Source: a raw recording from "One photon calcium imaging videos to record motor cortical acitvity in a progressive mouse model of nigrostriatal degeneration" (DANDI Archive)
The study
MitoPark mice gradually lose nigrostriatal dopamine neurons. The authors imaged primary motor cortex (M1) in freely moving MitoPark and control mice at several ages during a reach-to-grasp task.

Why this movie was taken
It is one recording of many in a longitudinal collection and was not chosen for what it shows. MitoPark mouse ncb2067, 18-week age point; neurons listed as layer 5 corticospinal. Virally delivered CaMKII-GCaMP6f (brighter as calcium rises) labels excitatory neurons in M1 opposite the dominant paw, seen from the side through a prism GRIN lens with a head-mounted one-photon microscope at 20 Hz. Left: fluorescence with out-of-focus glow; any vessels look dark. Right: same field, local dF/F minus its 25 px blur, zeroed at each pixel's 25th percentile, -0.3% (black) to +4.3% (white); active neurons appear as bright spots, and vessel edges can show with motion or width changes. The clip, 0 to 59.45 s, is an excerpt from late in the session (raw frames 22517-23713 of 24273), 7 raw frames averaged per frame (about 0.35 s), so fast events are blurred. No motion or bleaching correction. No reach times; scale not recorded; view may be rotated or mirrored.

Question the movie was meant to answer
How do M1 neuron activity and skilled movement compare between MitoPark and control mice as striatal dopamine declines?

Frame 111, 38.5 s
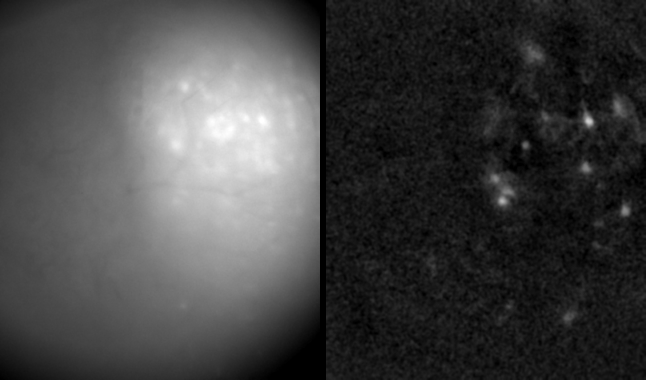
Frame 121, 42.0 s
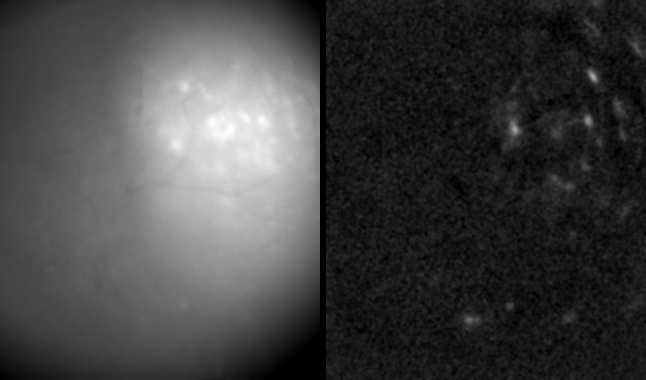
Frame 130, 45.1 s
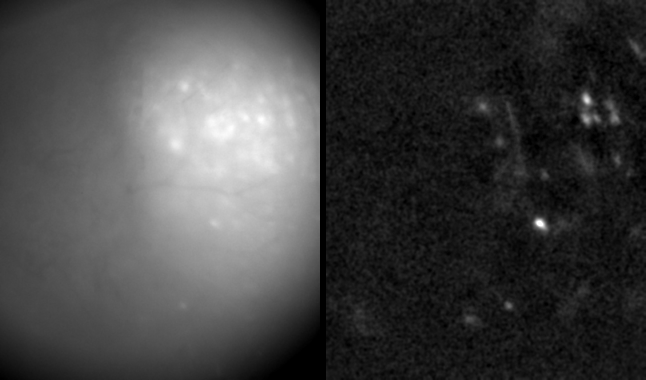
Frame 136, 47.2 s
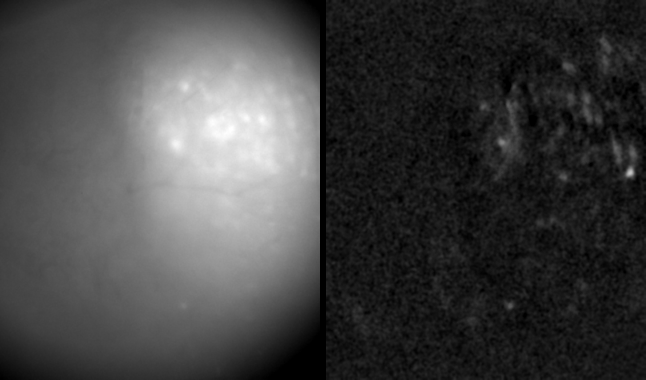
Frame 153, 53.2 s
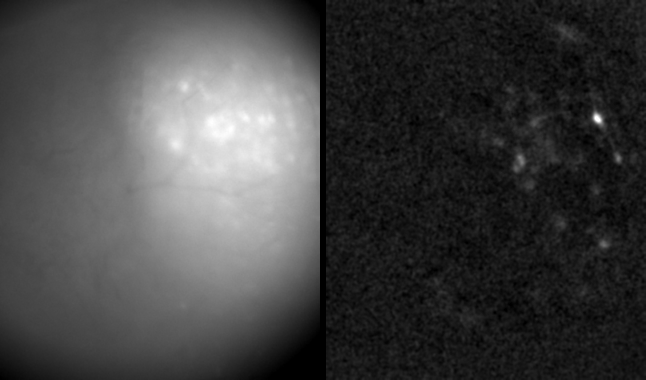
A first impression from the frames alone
A scattered set of about five neurons is active at 38.5-38.8 s and again at 56.7-59.5 s. Seen: by position, both episodes include the same bend pair, the same mid-outer soma and the same two distant lower cells. Other strongly active cells differ between the episodes. The notes describe the two episodes separately and do not link them. Inference: with about 3-14% of roughly 100 sites raised at any moment, so much overlap is unlikely if cells were recruited independently and equally. It would fit a recurring corticospinal ensemble, possibly one tied to a repeated movement. Higher firing rates in these cells, or a common arousal input, are simpler alternatives. Identity was judged by eye on sampled frames.

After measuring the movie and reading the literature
Five motor-cortex spots light up together twice
In one minute of recording from one parkinsonian mouse, 5 of 86 cell-like spots lit up in the same two short periods about 18 seconds apart; tests that search all times and count touching spots once do not show this is more than chance, and similar repeats occur in other mice, including a healthy one.

Excitatory cells in this mouse's motor cortex fire sparsely, and the first reader thought that about five scattered cells were active at 38.5 s and again near the end of the minute. The test that matters most, whether the overlap exceeds chance when all times are searched and touching cells are counted once, came out against a special group: p=0.16-0.24 in the processed panel and 0.19-0.35 in the raw-brightness panel at default thresholds. Alignment to reaching could not be run, because the clip has no reach times.

What is seen is still real. Five of 86 sites brighten strongly in both periods, out of 12 active in the first and 10 in the second: two neighbours at the vessel's lower bend, two outer cells and one cell in the distant lower row. They return to the same place within a pixel, while the image moves by about half a pixel at most. Four of the five have at most one other strong frame; the fifth has two.

Parts of the first account fail. The bright middle outer soma is two different cells, one per episode. One lower-row cell and a third bend cell are weak in the second episode. Recruitment spreads over two seconds each time.

Other measurements pull both ways. Counting every site, overlap is largest for exactly these periods (p=0.004; 0.035 in the raw-brightness panel), but some settings favour other times. Testing only the two chosen periods gives p below 0.01 after pooling, yet they were chosen after looking. Four of the five cells are above-median in overall activity, and quiet only outside the episodes. Adjacent bend cells correlate at 0.84 even after demixing, and core cells correlate weakly outside the episodes.

Processing could have shaped the result but probably did not create the spots. They appear in the left panel without blur subtraction or percentile zeroing. Averaging seven raw frames blurs onset order and can make staggered events look joint; one-photon glow can mix neighbours; and the 59 s excerpt leaves only two episodes, the second cut off.

Some recurrence appears in 4 of 5 other movies, including one of two controls, so nothing here points to parkinsonism; the source paper reports unchanged pairwise correlations. The group was not recognised in the same mouse at 14 weeks, with uncertain mapping. Recurring ensembles and movement-invariant layer 5B responses are already known. Shared drive during a repeated behaviour is the likeliest cause, chance the main rival; both are inference, as is corticospinal identity.

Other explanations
1) Chance overlap of sparse, slow events picked out afterwards (about 35%). For: pooled p=0.16-0.35, only two episodes, the second cut by the clip's end. Against: post hoc p=0.005-0.06.
2) Crosstalk inflating the count, a contributor to either reading (about 50% that it matters). For: A, B and C lie 10-15 px apart, B-C r=0.84 even after demixing, and pooling them removes significance. Against: separate peaks and time courses; N, P and Ll are far away.
3) Frequently active cells or general arousal (about 10%). For: C, P, N and B rank at the 62nd-85th percentile for overall active time, and C and P have 5 onsets each. Against: much of that time is the episodes; outside them the five rank at the 0-41st percentile, and shuffles keep each cell's rate. Field brightness rises only late in episode 2. Arousal is not excluded without behaviour.
4) Motion or focus artefact (<5%). For: motion at f101-109 precedes episode 1. Against: none >=0.25 px near episode 2; motion at f138-144 does not recruit the core; spots present in the registered left panel.
5) Parkinsonian hypersynchrony (<5%). Against: a control shows recurrence too, and the source paper finds no group difference in pairwise correlation.

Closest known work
Nearest opened: PMC8376248 (passages): recurring co-active ensembles of L2/3 visual-cortex cells, found with circular-shift-tested coactivity and Jaccard similarity of frame vectors. Same phenomenon and kind of test; different area, layer, two-photon method and far longer data. Left as new here: only an instance in deep M1 of a freely moving MitoPark mouse, and that instance is not secured.
PMC13252005 (passages): same dataset; pairwise synchrony and movement categories, no recurrent-pattern test in the passages read.
PMC9620742 (passages): layer 5B forelimb cortex gives mostly movement-invariant responses, so the same cells firing on repeated movements is expected; it has trial times, this clip does not.
Abstracts only: PMC10601372 (L5 IT neurons stably encode skilled movement), PMC10175564 (corticospinal activity time-locked to prehension), PMC6757377 (functional ensembles by projection).

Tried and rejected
Motion artefact: not supported by registration or left-panel traces. Same (262-271,120) soma in both episodes: rejected, two cells. B/C as one source: demixing gives different time courses but residual r=0.84, so unresolved. Overlap statistics over thresholds, windows, pooling and two nulls: unstable. Same test on the left panel, without the 25 px blur or percentile zeroing: significant unpooled for the count (p=0.035), not pooled. My earlier statement that core cells are among the quieter ones overall was wrong: it holds only outside the episodes. Cross-week map (image r=0.75): only P and briefly A clearly active; B-C r=0.64 on weak signal; lower-row mapping uncertain, so uninformative. Not run: full-rate CNMF-E, reach alignment, whole session.

